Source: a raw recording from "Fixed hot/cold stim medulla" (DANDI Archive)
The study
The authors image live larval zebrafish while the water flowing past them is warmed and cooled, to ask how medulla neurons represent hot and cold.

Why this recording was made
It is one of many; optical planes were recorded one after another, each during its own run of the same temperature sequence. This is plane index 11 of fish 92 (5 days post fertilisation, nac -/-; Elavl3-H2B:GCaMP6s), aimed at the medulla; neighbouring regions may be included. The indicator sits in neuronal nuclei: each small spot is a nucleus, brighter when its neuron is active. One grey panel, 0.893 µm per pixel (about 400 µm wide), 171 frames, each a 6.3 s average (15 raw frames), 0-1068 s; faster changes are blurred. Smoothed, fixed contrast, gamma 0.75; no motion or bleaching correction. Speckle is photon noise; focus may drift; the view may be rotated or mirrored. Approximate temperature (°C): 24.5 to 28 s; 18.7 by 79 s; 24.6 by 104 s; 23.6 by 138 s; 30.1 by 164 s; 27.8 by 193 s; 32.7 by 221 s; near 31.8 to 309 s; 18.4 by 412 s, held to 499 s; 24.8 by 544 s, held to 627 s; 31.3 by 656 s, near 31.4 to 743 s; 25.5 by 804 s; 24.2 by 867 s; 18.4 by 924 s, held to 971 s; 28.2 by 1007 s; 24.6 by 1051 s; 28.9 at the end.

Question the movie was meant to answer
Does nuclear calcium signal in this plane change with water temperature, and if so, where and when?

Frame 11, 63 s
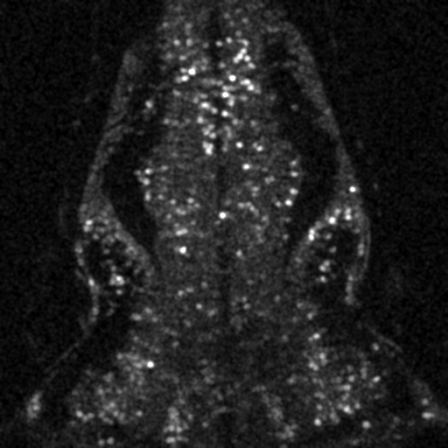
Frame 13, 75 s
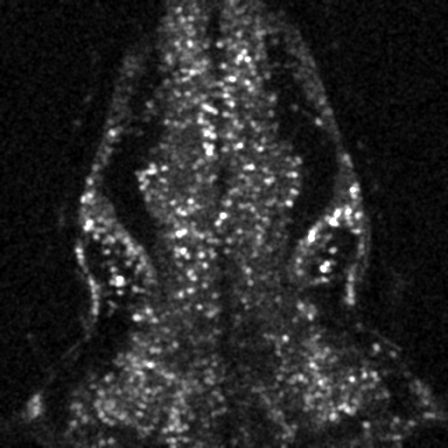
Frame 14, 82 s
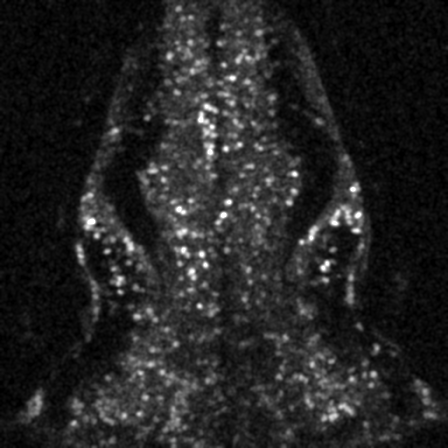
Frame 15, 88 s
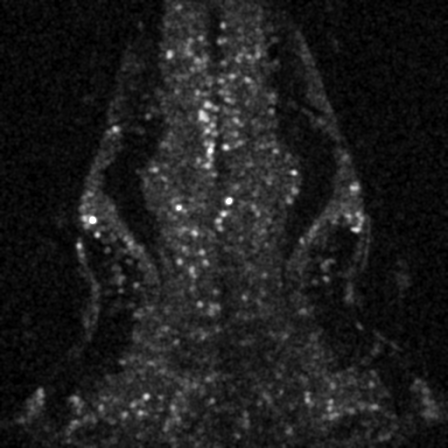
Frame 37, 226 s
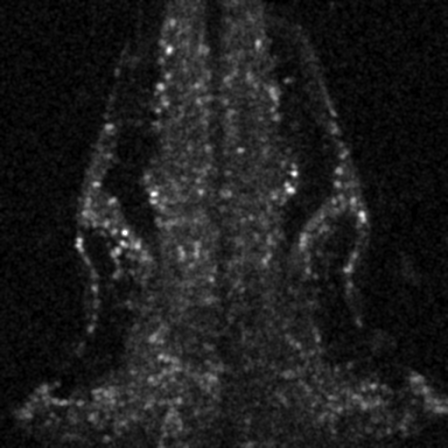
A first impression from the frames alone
Medullary cluster active in mild water, suppressed by warming and not standing out in deep cold. Seen: one recognisable cluster is lit at about 13-63, 113-138, 540-628, 854-892 and 1005-1055 s. It weakens at 138-151, 628-653 and 1055-1068 s as water warms. It appears before any deep cold, after cold and after heat, so rebound alone does not explain it. Inference: these neurons may be tuned to an intermediate temperature, or be tonically active and inhibited by warming. The background only anticipates hot and cold coding. Caveat: tissue slides with temperature, so the cluster may lie at a depth sampled only in mild states.

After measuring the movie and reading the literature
Mild-water neuron cluster mostly reflects shifting focus
A group of nerve cells in one young fish's hindbrain seems to light up only in mild water, but the surrounding tissue changes with it in a way that points to warming and cooling moving those cells in and out of the microscope's focus.

The decisive test, following these nuclei through depth, cannot be run: there is no z-stack and the other planes are elsewhere. Depth is inferred from tissue texture.

Seen: in one recording of one fish, 12 nuclei on both sides of the midline in the narrow medulla light together and recur. After in-plane registration their signal is 0.36-0.37 in two mild holds, 0.04-0.05 in both hot holds and 0.10 in both cold holds. But temperature alone predicts them poorly. They are dark at 23-26 C after heat (0.07-0.08), lit at 188-200 s in water of 28 C, and dark in the first frame at 24.5 C.

Tissue that excludes the cluster changes with them. A score of how well each frame's dim texture matches a mild template predicts their brightness outside the template with rho 0.87-0.94, over two regions and two templates; circularly shifted traces reach at most 0.28-0.38. Focus match beats closeness to 24.5 C in 12 of 12 nuclei using the rest of the brain and 11 of 12 using skin/ear. Where no frame above 29 C fell in the previous 200 s, focus still predicts better (0.73-0.92 against 0.30-0.42), so slow recovery from heat is not needed. At 23.5-25.5 C alone rho is 0.91-0.92 (33 autocorrelated frames). Adding hot or cold bright spots to mild frames lowers the score by only 0.02-0.05, less than the real hot and cold frames differ (0.10-0.32). In plane 5 of this fish a dark arch opens only in heat, an anatomical change.

Against this reading: with the skin/ear score, a positive temperature effect remains in 11 of 12 and 12 of 12 nuclei; with the rest-of-brain score it is positive in 5 of 12. At high match, frames above 29 C are dimmer (0.11, six frames), as are a few cold frames. Nuclei picked as mild-selective follow focus strongly in three of five other movies, but not in z15, and in z1 temperature predicts better. Shared fluctuations in the mild hold (r 0.57) may be real activity.

Could processing create it? The 6.3 s averages and smoothing would not make a pattern lasting minutes. Single-plane sampling without axial correction could, and is the proposed cause. Fixed contrast may saturate bright nuclei, but not produce their disappearance.

Inference, about 80%: warming and cooling move the tissue axially, and these nuclei are in focus mainly in some mild states. Real modulation on top of drift is not excluded. The mechanism of movement, its size and the cells' identity are untested. The nearest paper opened is PMC7318612, which describes axial artefacts in mice; the record mentions possible drift and the source paper was not found. What is left is a caution about this cluster, not a new cell type.

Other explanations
1. Tonic activity inhibited by warming, with slow recovery after heat: about 10%. For: dark after heat, dims at 628-653 s, dimmer above 29 C even at high match (n=6). Against: tissue outside the cluster changes with it; lit at 188-200 s and at 1030 s (27-28 C); dark in frame 1 before heat; falls in cold too; focus still predicts best in frames away from heat.
2. Tuning to intermediate temperature: about 5%. For: positive partial effect with the skin/ear score, and dimmer hot and cold frames at high match (few frames). Against: no consistent partial effect with the rest-of-brain score (5 of 12 nuclei); dark in mild water after heat.
3. Rebound after cold: about 2%. Against: lit at 12-63 s before deep cold and at 836-885 s after heat.
4. Masking in cold: affects visibility only; the nuclei's own signal drops too.
5. In-plane drift, bleaching, splicing: not supported. The pattern survives registration and returns late.
6. Some true activity or temperature modulation on top of drift: plausible and compatible with the main explanation. It is not measured separately here.

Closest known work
PMC7318612 (opened, passages) is nearest: axial shifts of several microns in two-photon imaging cause intensity fluctuations in small structures, corrected with a reference volume and anatomical marker. Same: z-motion linked to the variable under study can look like a response. Differs: synapses in running mice, with measured z; here nuclei in fish with temperature, and z inferred. What is left as new is only the local caution that this recording's mild-state cluster follows focus.
PMC10883660 (opened, passages): larval zebrafish inferior olive, visual responses; at most a lead for anatomical identity, untested here.
PMC9946826 (abstract only): mouse cortical neurons respond to cooling and/or warming; different tissue.
PMC12214772 (abstract only): brain motion confounds two-photon calcium signals; different animal and correction.

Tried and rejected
Dark-gap area as a depth measure in plane 11 was dominated by the cold-driven rise in the brightness used for its threshold, and in plane 5 it only marks heat. The plane-15 texture score is too poor to decide (template 0.50, other mild windows 0.26-0.38). Early/late split templates are inflated by self-inclusion. One script failed on syntax and was rerun. In the wider set of 45 mild-selective nuclei the partial was 0.90 for focus and -0.24 for temperature; the negative sign did not hold with the skin/ear score, so no weight is put on it.

